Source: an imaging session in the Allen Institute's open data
# In the middle layers of mouse visual cortex, each kind of stimulus favours different cells, and so does a blank screen

A high-contrast grating drifting across a whole monitor ought to be a powerful stimulus for primary visual cortex. In the piece of cortex described here, it produced about as much activity as an empty grey screen: 0.48 large calcium transients per cell per minute, against 0.46. Yet the cells reported the grating's direction correctly on 84% of trials. The stimulus changed which cells were active and left the total almost alone.

That exchange of cells ran through the whole hour. Gratings, spots, photographs and a movie each drove a largely different group of neurons hardest. One small group came on when the screen went blank, and another when it apparently went dark. Responses grew during running, and small shifts of the eye changed the pattern far more than the passing minutes did.

## The circuit and the experiment

Signals from the eye reach primary visual cortex through the thalamus, whose axons end most densely in layer 4. Excitatory cells there respond to a small part of the visual field, their receptive field, and pass the result to the layers above and below. Inhibitory cells weigh that response against the surrounding scene and the animal's state.

This Allen Institute session followed excitatory neurons carrying the calcium indicator GCaMP6s in one 16-week-old male mouse. Six planes, 242 to 322 µm deep, were each imaged six times a second for 59 minutes. Depth and the small cell bodies suggest lower layer 3 and layer 4. Many neurons showed in more than one plane, so 1,986 outlines reduce to about 1,224 cells. Silent neurons are easily missed.

The mouse had no task and was free to run. It saw gratings drifting in twelve directions, two seconds on and one off, either full screen or in a 30° patch, along with scattered bright and dark spots, photographs, and a 30-second movie repeated 30 times. Each kind of stimulus had one block in each half of the session, and five minutes of grey came once. The mouse ran for 6% of the first 45 minutes and 65% of the last 13.

The patch evoked tuned responses in 44% of cells and the full-screen grating in 27%. Spots revealed a receptive field in 33%, and 26% distinguished among photographs. The movie modulated 92%, often weakly. In each case chance would give 1%.

Percentages of fluorescence below are changes relative to a cell's typical brightness, after subtracting most of the glow of the surrounding fibres. All measurements come from this one session. Other work and guesses are marked as such.

## 1. Each kind of stimulus favours different cells

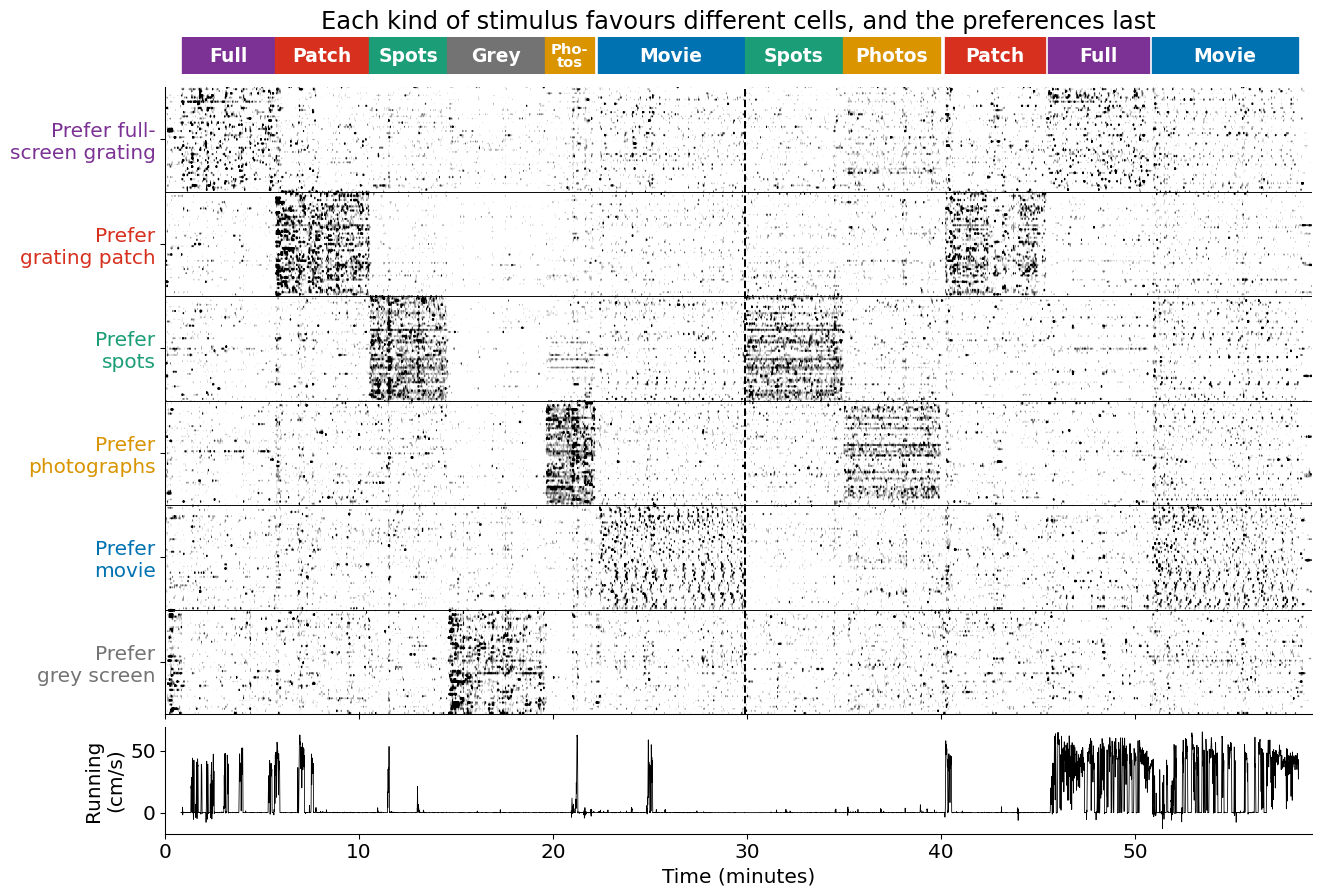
Each band in the figure holds the 50 cells that most favoured one condition before the dashed line, with activity shown dark. When a stimulus returned in the second half, the same cells returned with it.

This held across the whole population. The cells' mean activity in one block correlated with their activity in the later block of the same kind at 0.89 for spots, 0.86 for the patch, 0.75 for the movie and 0.70 for full-screen gratings. For photographs, where the first block used only 12 of the 118, it was 0.54. Between different kinds of stimulus the correlation averaged below 0.2. Of the most active tenth of cells in a block, 46 to 69% were in the top tenth again for the same kind of stimulus, and 19% for another kind.

Running does not explain the division. With the mouse still, the correlations were 0.52 to 0.88 within a kind and again averaged below 0.2 between kinds. Position in the tissue explains little of it, although patch tuning rose from 25% to 62% of cells towards the side whose receptive fields lay under the patch. The preferences were graded and overlapping. A receptive field for spots neither predicted nor excluded tuning to the patch: 168 cells had both, where chance predicts 177. Nearly every group joined in during the movie.

Activity was sparse. The median cell produced 0.64 large transients a minute, each raising fluorescence by about 39% and lasting 1.8 seconds at half height. Transients came in clusters, with intervals about 1.4 times as variable as those of a random process. A typical photograph clearly drove 1% of cells, and a selective cell typically answered 2 or 3 of the 118. No small elite dominated the hour, since the busiest tenth of cells supplied only about a quarter of the transients.

The Allen Institute's larger survey also found that responding to one stimulus class poorly predicts responding to another (de Vries and colleagues, 2020). The probable mechanism is a high threshold acting on several requirements at once. A cell would burst only when position, size, orientation and timing all suit it, and each kind of stimulus would satisfy a different few.

## 2. Some cells prefer an empty screen, and others apparently darkness

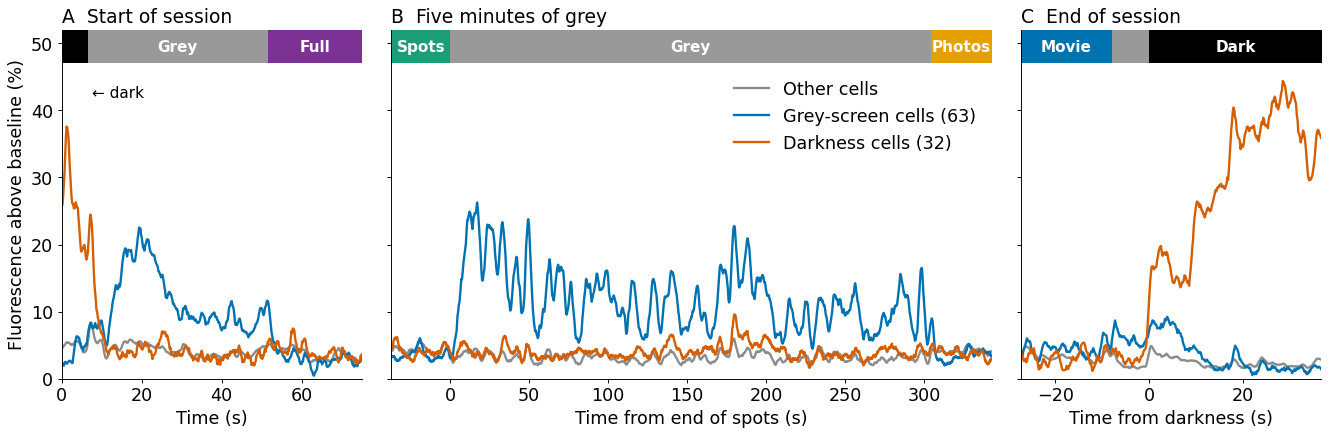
Sixty-three cells, 5% of the population, were more active during the five grey minutes than in any stimulus block. They produced about 3 transients a minute on grey and fewer than 1 during stimuli. The other cells managed 0.33 on grey. This twentieth of the population therefore supplied 32% of the transients that would ordinarily be called spontaneous.

They came on slowly (panel B). After the spots ended, their fluorescence took about 7 seconds to climb halfway. It peaked at 23% after 10 to 20 seconds and settled near 11% after two minutes, against 3% in other cells. It fell back within about 3 seconds when photographs began. Little was needed to hold these cells down: a handful of spots flashing on an otherwise grey screen kept them near the level of the rest.

The preference reappeared in other blank periods. In the 40 seconds before the first grating, the group averaged 12%, the same as in the long grey period (panel A). It rose in all four longer pauses between blocks, and on 14 of the 16 trials in which a grating was omitted, while the other cells on average declined. The pupil was at its smallest on grey, but drowsiness is an unlikely cause. At matched pupil size the group stood at 12% on grey and 3 to 4% during stimuli.

The session also holds an accidental experiment. In its first 6 seconds, and again 37 seconds before the end, the pupil opened far wider than at any other time. The screen was probably dark, though this was not logged and pupil tracking then failed. The grey-screen cells were mostly quiet in both episodes. A different 32 cells, quiet on grey, climbed to an average of 31% in the final one (panel C). Those same cells had averaged 27% in the opening one nearly an hour earlier, though only two in five were strongly active. The circuit thus seems to distinguish two kinds of empty view, although the evidence rests on two brief episodes.

Neurons suppressed by contrast have been reported in the retina, the thalamus and mouse visual cortex, though not every survey finds them (discussed by Tang and colleagues, 2016). The grey-screen cells could inherit such input. Their slow rise suggests a second ingredient, perhaps recovery from adaptation or a gradual release from inhibition. Both ideas are guesses.

## 3. Activity on grey carries only a faint trace of the visual patterns

During the five grey minutes, 48% of cells produced no large transient at all. The population rose and fell together, but this shared fluctuation accounted for only 4% of a cell's variance. Pairs of cells correlated at 0.028 on average, and even that may be mostly leftover glow, since subtracting all of it left 0.003.

Cells with the same visual preference were only slightly more likely to fluctuate together. Pairs preferring the same direction correlated at 0.033, and pairs preferring perpendicular directions at 0.029. Beyond the shared fluctuation, the ten main population patterns evoked by the patch carried 1.3 times as much variance on grey as arbitrary patterns did. Patterns from one patch block carried about 10 times as much in the other.

The resting circuit was therefore doing little to replay its visual responses, in line with larger recordings (Stringer and colleagues, 2019). Connections between similarly tuned cells probably leave the faint trace. At rest, most of those cells may sit too far below threshold for the connections to recruit them. Imaging misses many single spikes, so weaker coordination could have gone unseen.

## 4. A large grating cancels most of its own drive

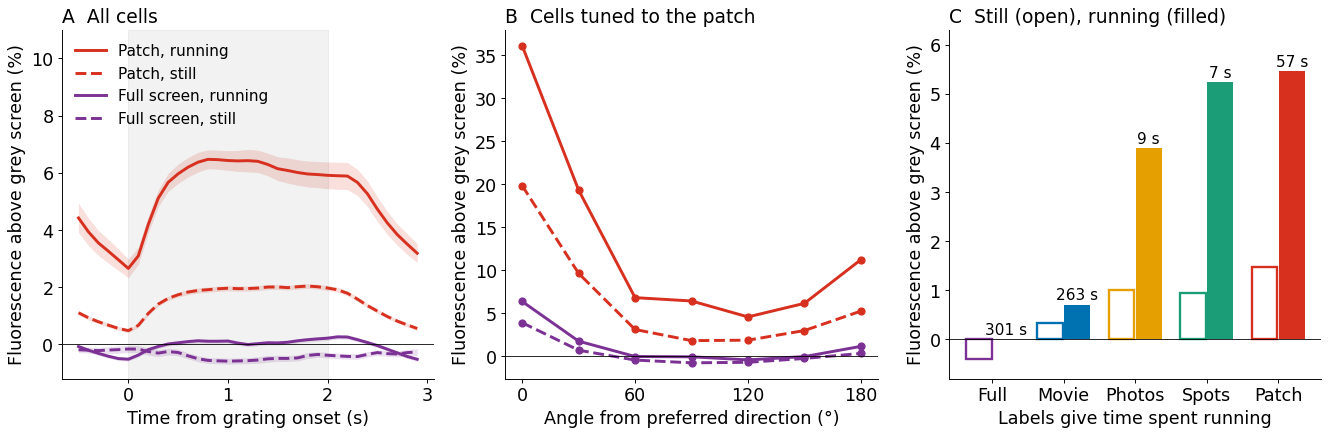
In the still mouse, the patch raised mean fluorescence 1.9% above the grey-screen level. The full-screen grating, which covers the patch and much more, lowered it by 0.5% (panel A). That small deficit came from silencing the grey-screen cells, and the rest of the population averaged no change. Over whole blocks, the patch evoked 1.05 transients per cell per minute, more than twice the full-screen rate.

This surround suppression was strong in the 543 cells tuned to the patch (panel B). Their preferred grating raised fluorescence by 20% as a patch and by 3.9% at full screen, a loss of 80%. Many receptive fields lay off the patch's centre, so its edge may have driven some cells. But the 50 cells with fields nearest its centre also lost about 80%.

Cells tuned to the full screen lost only a fifth, falling from 13% to 10.5% at their own preferred grating. With cells and gratings chosen from both sizes alike, the loss was about 70%.

Information survived the suppression. On single held-out trials, the population identified which of twelve directions was shown 84% of the time for the full screen and 89% for the patch, against 8% by chance. The full-screen score was about 70% on still trials and 96% on the more numerous running ones. Among the 195 cells tuned to both sizes, 85% kept their preferred orientation to within 30°.

In the upper layers, somatostatin-expressing inhibitory cells pool excitation over a wide area and suppress their neighbours when a stimulus grows (Adesnik and colleagues, 2012). Similar inhibition, added to suppression already present in the thalamic input, probably operates here. It would remove the broad, weakly tuned part of the response and leave the few best-matched cells to carry the message.

## 5. Running amplifies the response without lifting the suppression

Running tripled the population's fluorescence during the patch, from 1.9% to 6.1% above the resting grey level. The rise at each onset grew 2.3-fold. With the full-screen grating, at similar speeds, the population moved only from −0.5% to 0.1%. Single bouts during spots and photographs also brought large increases, whereas the movie gained little (panel C above, which averages whole blocks).

In patch-tuned cells, running scaled the preferred response by a similar factor at both sizes: from 20% to 36% for the patch, and from 3.9% to 6.4% for the full screen. Cells tuned to the full screen also doubled their preferred response. Suppression in patch-tuned cells was 80% at rest and 82% during running. Measured from the moment before each grating, the figures were 82% and 75%, so a slight relief is possible.

This is unexpected, because electrical recordings have shown that locomotion markedly weakens surround suppression in mouse visual cortex (Ayaz and colleagues, 2013). That study used gratings up to 60° across. A whole screen may recruit more inhibition than running can overcome.

The patch result rests on 22 trials in four short bouts, though each bout showed it, with responses of 5.1 to 8.0%. The eye also shifted during running. Nine still trials with a similar gaze gave 2.7%, so gaze may explain about a fifth of the increase. Fatigue from the long final run is unlikely to explain the weak full-screen response, because short early bouts gave only about 0.5%. Complete subtraction of the surrounding glow halved both patch values and left the tripling intact. Running and pupil dilation came together, so either movement or arousal could be responsible.

The simplest account is a gain that multiplies whatever drive survives the surround. Where excitation and suppression already cancel, there is little to multiply.

## 6. Shifts of gaze halve the likeness of movie repeats

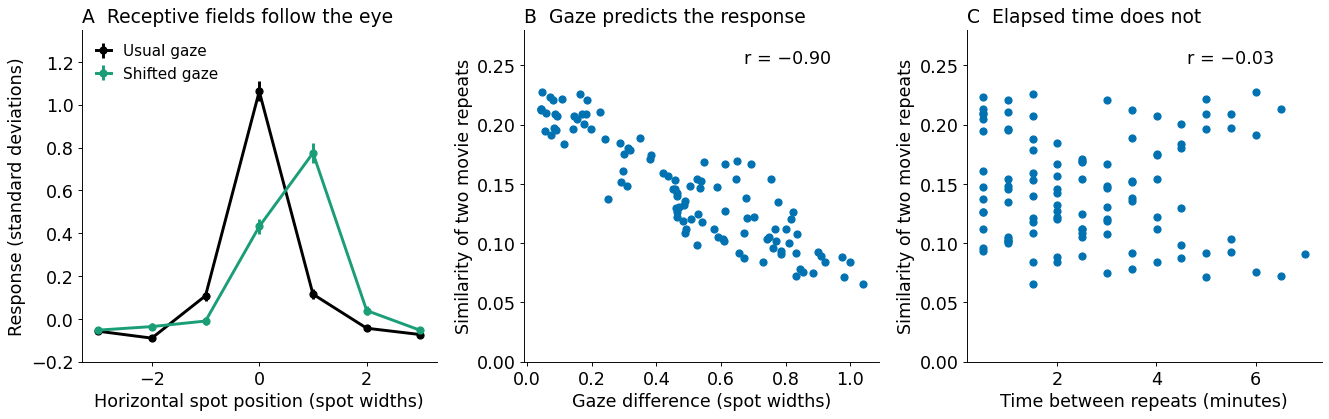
The receptive fields revealed by spots were small and specific. A spot beside the best position evoked about a tenth of the peak response, and a spot of the opposite brightness in the best position evoked still less. When the mouse held its eye away from the usual position, the fields moved across the screen by about 0.7 of a spot width, roughly 6° if a spot spans 9° (panel A).

During the first 15 movie repeats the mouse was nearly always still, but its eye jumped about 14 times and sometimes stayed put for over a minute. The similarity of the population's response on any two repeats closely followed the difference in gaze, with a correlation of −0.90 (panel B). Repeats seen with nearly the same gaze had a similarity of 0.21, out of a possible 1. Those seen more than about 6° apart had 0.10. Allowing for pupil size and elapsed time left the relation unchanged. It recurred in the second movie block at −0.80, where running also contributed.

Elapsed time, up to seven minutes, predicted nothing (panel C). What might have passed for a changing code was largely a moving eye, placing different parts of the picture on small receptive fields.

Gaze was not the whole story. At matched gaze, moment-by-moment similarity between still periods was 0.19 within the first block and 0.16 across the half hour between blocks. It fell to 0.13 when the mouse was running in the later block. Enough stayed constant for patterns from one block to identify the correct second of the movie in the other 85 to 90% of the time.

## 7. Adaptation is weak in the still mouse

Within a two-second patch, tuned cells in the still mouse kept about 90% of their estimated firing from the first second to the next. During running they kept about 70%, so the extra gain was strongest at onset. Cells tuned to the full-screen grating did the reverse at rest, and grew at least 50% more active in the second half. These estimates depend on allowing for the indicator's slow decay.

Longer repetition wore little away. The patch evoked 2.0% in its first block and 1.8% some 35 minutes later. A loop of twelve photographs evoked 0.4% on its first five passes and 0.5% on passes 16 to 20. Over all 40 passes, the response followed pupil size, with a correlation of 0.73, or 0.49 without the five in which the mouse moved. The aroused cortex was less steady. The patch response roughly halved during each of the two longest running bouts, and when the movie returned, activity fell from 2.6% to 0.4% over four repeats.

A plausible reason for the steadiness at rest is that sparse cells are seldom driven long enough to tire.

## 8. Large cells at the bottom of the volume respond to the full screen

Along one edge of the two deepest planes lay 67 cells with about 1.8 times the cross-section of their neighbours. Their size and placement suggest that the planes cut the layers at a slant and entered layer 5, although nothing here confirms that identity.

Of these cells, 48% were tuned to the full-screen grating, against 24% of small cells on the same side of the volume. Part of that gap may reflect their stronger signals, since about a third of small cells with equally strong signals were tuned. Tuning to the patch was equally common in large and small cells, at 33% and 31%. The large cells produced about as many transients for the full screen as for the patch, 1.3 and 1.2 a minute, whereas their small neighbours produced 0.4 and 1.0.

This need not mean weaker suppression. Receptive fields on that side lay off the centre of the patch, and the least noisy small cells there also showed little preference for it. If the large cells are layer 5 pyramidal neurons, their wide dendrites could pool enough input to keep signalling broad patterns that leave most of the cells above them quiet.

## What this circuit does

In this mouse, the middle layers responded most to local contrast and heavily discounted a pattern that filled the view. Their message lay in which few cells were active, and even a blank screen had its own cells. For anyone using grey as a baseline, that matters: it is one more stimulus, and part of the circuit prefers it.

